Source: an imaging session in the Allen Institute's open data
# A mouse that paces itself by moving dots, and a cortex that keeps the background apart from a lone object

Nothing was asked of this mouse. It ran on a wheel, unrewarded, while dots drifted across a screen that its running did not control. Yet the dots set its pace. When they flowed one way it sped up from 23 to 32 cm/s in little more than a second, and when they flowed the other way it slowed to 19 cm/s. A small patch of dots moving against the flow did not sway it.

Its visual cortex had much the same priorities. Hundreds of cells reported the direction of the background, and only about twenty grew more active when a patch moved against it. The patch also had a few devoted cells, some of them strikingly reliable, but the strongest fell almost silent unless the patch was alone on the screen. Other rare cells waited until the dots had vanished and then reported which way they had been moving.

## The system and the experiment

Image motion has two main causes. An animal's own movement sweeps the whole scene across the retina, producing optic flow, while another creature's movement disturbs only a small part of it. In the mouse, motion signals pass from primary visual cortex (V1) to a ring of higher areas, including the anterolateral (AL), rostrolateral (RL) and anteromedial (AM) areas. Earlier work found stronger responses to coherent dot motion in AL and AM than in V1 (Sit and Goard, 2020; PMC7366664).

This 69-minute session followed 754 excitatory cells in a four-month-old male, using the calcium indicator GCaMP6f: 247 in V1, 156 in AL, 214 in RL and 137 in AM. Each area was imaged at an upper plane (153–181 µm below the surface) and a deep plane (263–301 µm). Response sizes given as percentages are rises in fluorescence relative to a cell's baseline. Timing is good to about a tenth of a second.

The mouse first saw small gratings that mapped receptive fields, the parts of the screen each cell watches. Two minutes each of full-screen gratings (one second on, half a second off), a grey screen and a black screen followed. Then came 2,024 one-second showings of bright dots on a dark screen, half a second apart. The dots filled the screen (the field), or only a small central disc (the patch), or both, with patch and field moving in different directions. Either all the dots moved together, or 60% did, or occasionally none. The mouse ran for 84% of this block.

I call rightward motion on the screen "front to back", the flow that forward running would produce. This assumes the usual placement of the screen before the right eye.

## 1. Front-to-back flow acts as a brake

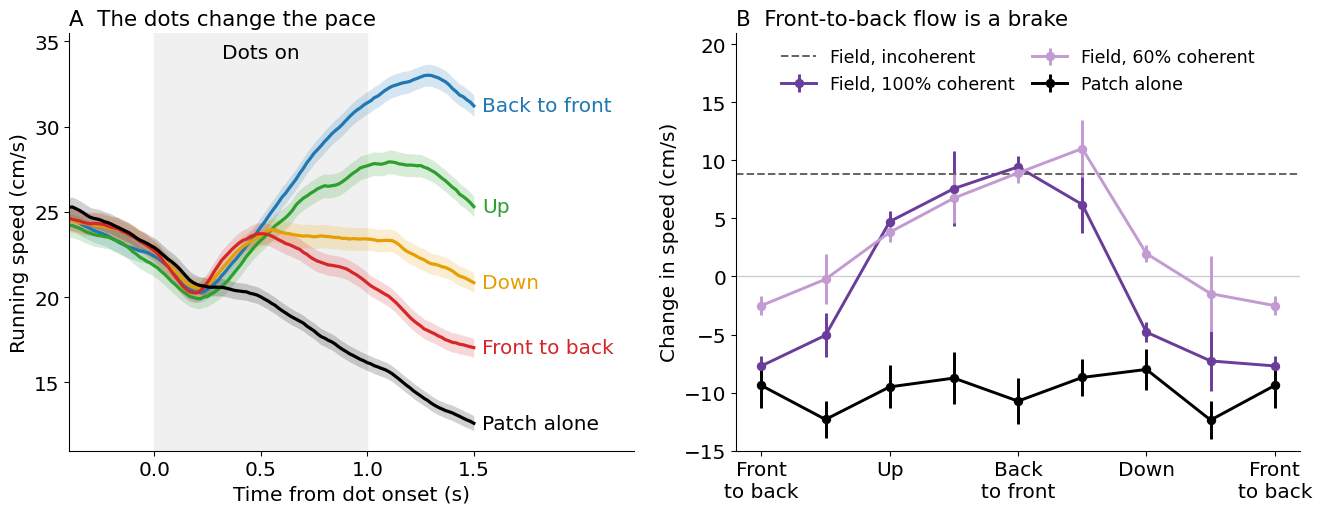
On trials that began with the mouse running, a back-to-front field raised its speed by 9.2 ± 0.6 cm/s (mean and standard error, measured in the half second after the dots ended). A front-to-back field lowered it by 5.2 ± 0.6 cm/s. Upward and downward flow fell in between. The two horizontal directions began to differ about 0.55 s after onset. The gap between them was 12 to 18 cm/s in every quarter of the block, so it did not wear off over 50 minutes.

Incoherent dots suggest which direction does the work. They sped the mouse up by 8.8 ± 1.6 cm/s, as much as back-to-front flow did, although there were only 34 such trials. A lone patch, which left the screen nearly dark, slowed it by 9.6 cm/s whichever way its dots moved. A screen full of dots therefore seems to encourage running, and front-to-back flow opposes this. The brake grew with the strength of the motion: speed fell by 2.5 cm/s at 60% coherence and by 7.7 cm/s at 100%. Fully coherent downward flow braked too, by 4.8 cm/s.

When patch and field disagreed, only the field counted. Its horizontal motion moved speed by 7.1 cm/s either side of the mean, against 0.2 ± 0.4 cm/s for the patch.

This looks like a speed regulator, in which fast backward flow means "you are going too fast". Visual flow is known to influence walking speed in people (see the review PMC9745880). One screen cannot separate slowing from an attempt to turn with the dots, however, and a turn could also register on the wheel as a change of speed.

## 2. Large, deep AL cells carry the clearest direction signal

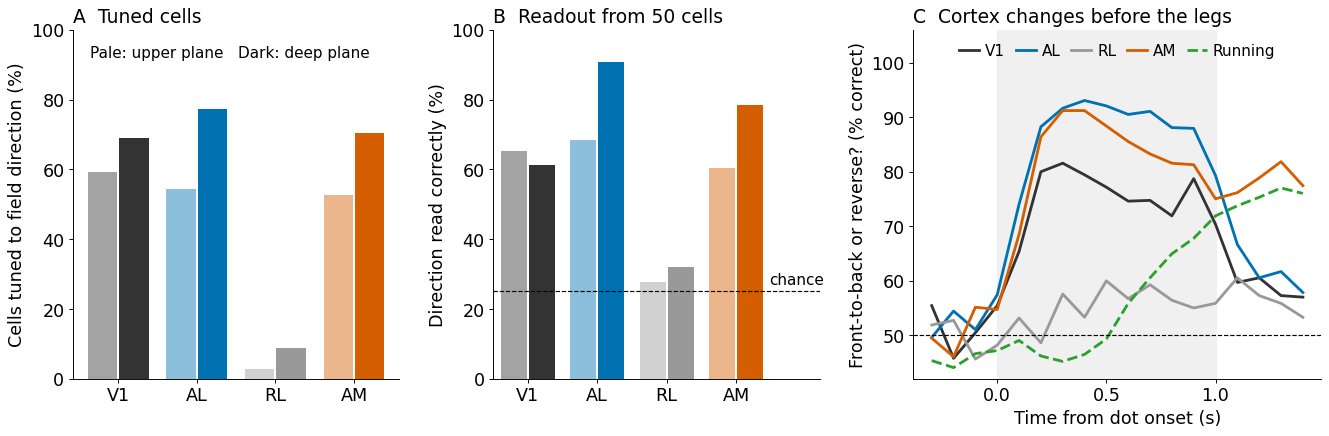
The direction of the field affected 63% of cells in V1, 62% in AL and 61% in AM, where chance would give 1%. A typical tuned cell gave about 30% as much activity for the opposite direction as for its best. Single responses were erratic, but together the cells identified which of four directions had been shown on 98% of held-out trials.

The planes were far from equal. Fifty deep AL cells gave the right answer 91% of the time and fifty deep AM cells 78%. The same number from V1, or from the upper planes of AL and AM, managed 60–68%. The two best planes also held visibly larger cell bodies, about 17.5 µm across against 12–13 µm elsewhere. They may be layer 5 pyramidal cells, despite a nominal depth of only 300 µm. Such cells could pool many weakly tuned inputs into a dependable output. They also had the cleanest calcium signals. Against cells of equal signal quality, deep AM lost its lead, but deep AL stayed 15 to 20 percentage points ahead.

Because the dots changed the running, this tuning could have been a motor signal in disguise. Mostly it was not. The population told the two horizontal directions apart with 90% accuracy by 0.2 s, about a third of a second before the legs did. The patterns seen during running still identified direction on 83% of trials when the mouse stood still. Of the 348 tuned cells, 298 stayed tuned after allowing for speed, pupil, gaze and slow drift.

Coming first does not make these cells the cause of the braking. For a given stimulus, a stronger early cortical direction signal did not predict a larger change of speed (correlation −0.05 over 571 trials). My guess is that the brake runs through subcortical motion pathways, or through cortical cells not sampled here.

RL was the exception. Only 6% of its cells were tuned, and almost none had a measurable receptive field. Its signals were weaker, but even among cells with clear calcium transients just 9% were tuned, against 67–69% elsewhere. Other work finds RL rich in optic-flow cells and biased to the lower visual field (PMC9745880). This piece of RL may have been looking mostly off the screen, although one of its cells responded strongly to the central patch. Its weak tuning says little about the area as a whole.

## 3. A small minority of cells signal conflicting motion

A circuit built to detect moving objects should respond more when the patch moves against the field. Most cells here showed no such change. But 19 of the 754 grew more active as the patch turned away from the field's direction, and 29 grew less active, where chance would give about four of each. The ten clearest rising cells were typically 1.7 times as active for a strongly conflicting patch as for motion that agreed or nearly agreed, on trials other than those used to find them. Running and gaze did not explain the rise. Most of the rising cells barely responded to the patch alone, so they needed the background as well.

AL, whose receptive fields overlapped the centre of the screen, held the most of both kinds, with 8 rising and 15 falling. One of its cells was four times as active for a strongly conflicting patch as for a uniform field. Total AL activity fell by about 15% as the patch turned to the opposite direction, but two very active cells supplied 70% of that fall.

The falling cells behave as if they add up agreeing motion over a wide region, so that a dissenting patch removes some of their drive. The rising cells may be released from a surround that inhibits most when it moves with the centre. Cells in the mouse's superior colliculus, a midbrain visual centre, are known to signal such motion contrast (PMC6050041). Its rarity in V1 here is weak evidence, because those cells were usually looking beside the patch (finding 6).

Agreement among the field's own dots also mattered. Deep V1 was 37% less active for fully coherent dots than for incoherent ones, although three cells supplied over half of the difference and upper V1 showed none. Only 4% of V1 cells preferred full to 60% coherence, while 15% preferred the noisier version. In AL and AM about a fifth of cells went each way. Noisy dots offer every local motion detector an occasional dot in its favoured direction, which would suit V1. Cells that reward coherence appear mostly at the next stage.

## 4. A few cells respond to the patch only when it is alone

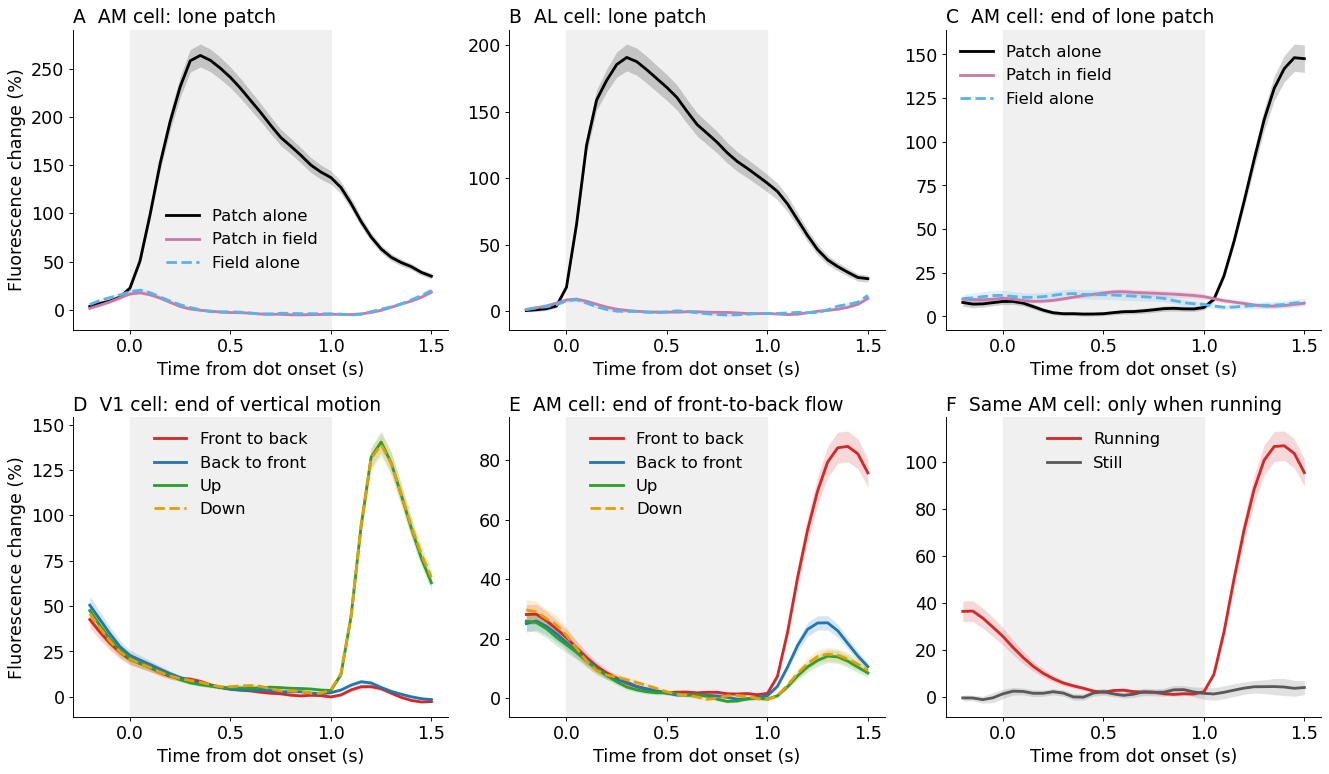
The field raised fluorescence in 178 cells and the lone patch in 36. Only three cells belonged to both groups. Surrounding the patch with the field cut the patch cells' activity by a median of 70%, measured on trials other than those used to find them.

The six strongest patch cells, three in AM, two in AL and one in RL, lost 91–99% of their activity. The AM cell in panel A rose by more than 50% on 273 of 333 lone-patch trials, and on none of 977 trials with the patch inside a field. Its signal was more than 15 times that of the surrounding tissue, so it was the cell's own.

None of the 36 was reliably tuned to the direction of the patch's dots. They seem to report that something small and isolated is present, without saying how it moves. The likely mechanism is surround suppression, which in V1 depends partly on somatostatin interneurons that gather excitation over a wide area (Adesnik and colleagues, 2012). In the strongest cells the suppression was nearly total even though the surround always moved differently from the centre.

There is a rival reading. Four trials in five contained a field, so a lone patch was also a missing field and a longer spell of near darkness. Some of these cells were already creeping upward in the gap before the dots appeared. All six of the strongest fired afresh when one lone patch followed another, which darkness alone would not explain. With no blank trials, however, a response to the patch cannot be fully separated from a response to the field's absence.

## 5. Some cells report motion after it has gone

Twenty-eight cells responded when a field ended and 28 when a lone patch ended, with only four in common. Deep AM held 11 of the patch-ending cells among its 61. The one in panel C responded strongly after 55% of lone patches but after only 1% of patches shown within a field. The separation between object and background therefore outlasts the stimulus.

In 32 cells the response to the end of a field depended on which way it had moved. The V1 cell in panel D was silent while the dots were on. It then rose by 104% after upward motion and 106% after downward motion, but by 1% after either horizontal direction. The 11 such cells in V1, lifted by this extreme one, averaged 25% after their best direction, 18% after its opposite and 1–2% after the perpendicular ones. Several of them thus retain the axis of motion and discard its sign.

Fast dots are known to act on mouse cortex like streaks drawn along their path (PMC9804142). My guess is that these cells see the streaks' afterimage, or rebound from inhibition tuned to the streaks' orientation.

The AM cell in panels E and F kept the sign. It rose by 69% when front-to-back flow ended and by 12–21% after other directions, and this preference held at matched running speeds. Its response to the end of front-to-back flow was 87% in the running mouse and 1% in the still mouse. Two other AM cells behaved alike, rising by 50% and 26% during running and by 6% or less at rest. This is what "mismatch" cells should do, firing when the flow that ought to accompany running disappears.

The evidence for that reading is thin. Six of the 13 such AM cells preferred front-to-back flow, too few to establish a bias, and they were not reliably more one-directional than those in V1. The V1 cell in panel D was also five times stronger during running. Muzzu and Saleem (2021; PMC8655498) argued that ordinary feature tuning, amplified by running, can produce mismatch-like signals. Because the wheel never controlled the dots, this session cannot decide between the two accounts.

## 6. Running moves V1's view by about 20 degrees

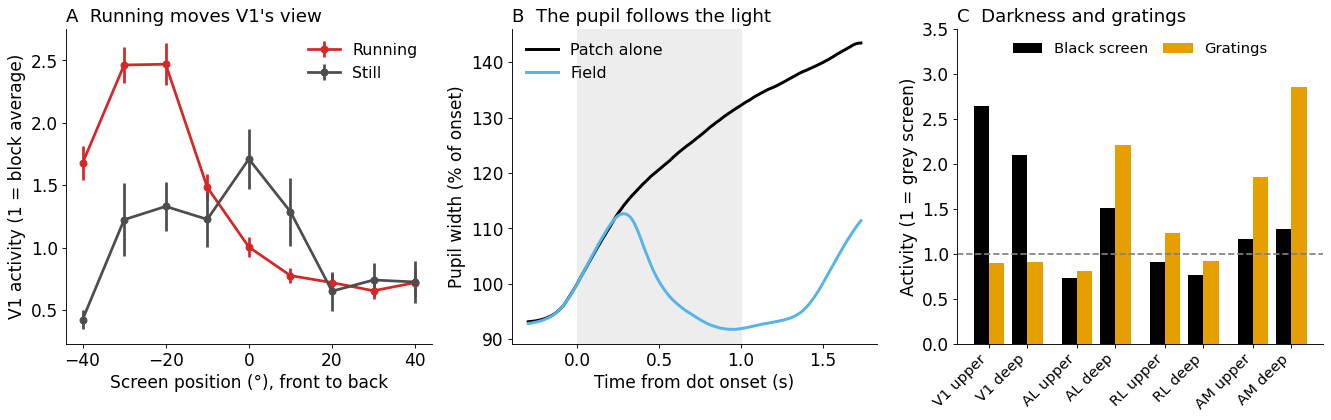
When this mouse ran, its eye swung forward and stayed there. The V1 cells' combined receptive field lay about 7° in front of the screen's centre in the still mouse and 26° in front during running. Sorting trials by measured eye position gave nearly the same shift, so eye rotation probably explains it.

Running therefore carried these cells' view off the central patch. V1 was about 2.5 times as active during a lone patch when the eye sat back as when it pointed forward, and the advantage held among running trials alone. Full-screen dots cannot be escaped in this way, and for them running had its familiar amplifying effect. In the last 16 minutes, when running and rest alternated, it multiplied activity by 2.5 in V1, 2.0 in AL and 1.3 in AM. During a lone patch it raised V1 activity only 1.4-fold, probably because the lost view offset much of the gain.

The pupil mainly followed light. It began to constrict about 0.3 s after a field appeared and narrowed by 19% from that peak. On lone-patch trials it widened by 43% over 1.7 s, even as the mouse slowed down. Running widened it by only 14%, so in this block pupil size is a poor guide to arousal.

## 7. Darkness drives V1 more than full-screen gratings do

At similar running speeds, V1 was 2.3 times as active facing a black screen as facing a grey one. Two-thirds of its cells shifted in this direction, and the rise was still 2.2-fold in the second minute. The other areas changed less, by factors of 0.7 to 1.5. V1's rise was clear only during running: in the 15 or so still seconds on each screen, the ratio was 1.1.

The block of high-contrast full-screen gratings left average V1 activity at 0.9 times its grey-screen level, although 11% of its cells were tuned to them. The same block raised activity 2.2-fold in deep AL and 2.9-fold in deep AM. Five cells supplied about four-fifths of the AM increase, and three of them fired mainly in the gaps between gratings, like the cells that respond when dots end. One averaged nearly 700% above baseline over the two minutes, against 5% on grey, and was about five times as active in the gaps as during the gratings. Much of AM's rise may therefore be a rebound each time a grating stops.

For V1, my guess is that a large, bright screen recruits inhibition and that darkness releases it. Most V1 cells are known to be suppressed by large stimuli, though less so during running (PMC3661981). Size alone cannot be the explanation, since full-screen dots on a dark background drove V1 to 3.6 times its grey-screen level. Each block was shown only once, in a fixed order, and the mouse averaged 5 cm/s during the gratings against 18 cm/s on grey, so a change in arousal could also contribute.

## What this session adds

In this one animal, wide-field motion dominated both behaviour and cortex. It set the running speed, tuned about three-fifths of the cells in V1, AL and AM, and shut down the strongest responses to a small patch. The sampled cells distinguished a lone object from a moving background very well, while only 2–3% grew more active when an object moved against that background. The viewing was also less passive than its design implies, because the dots changed the running, and the running changed both V1's gain and where it was looking.

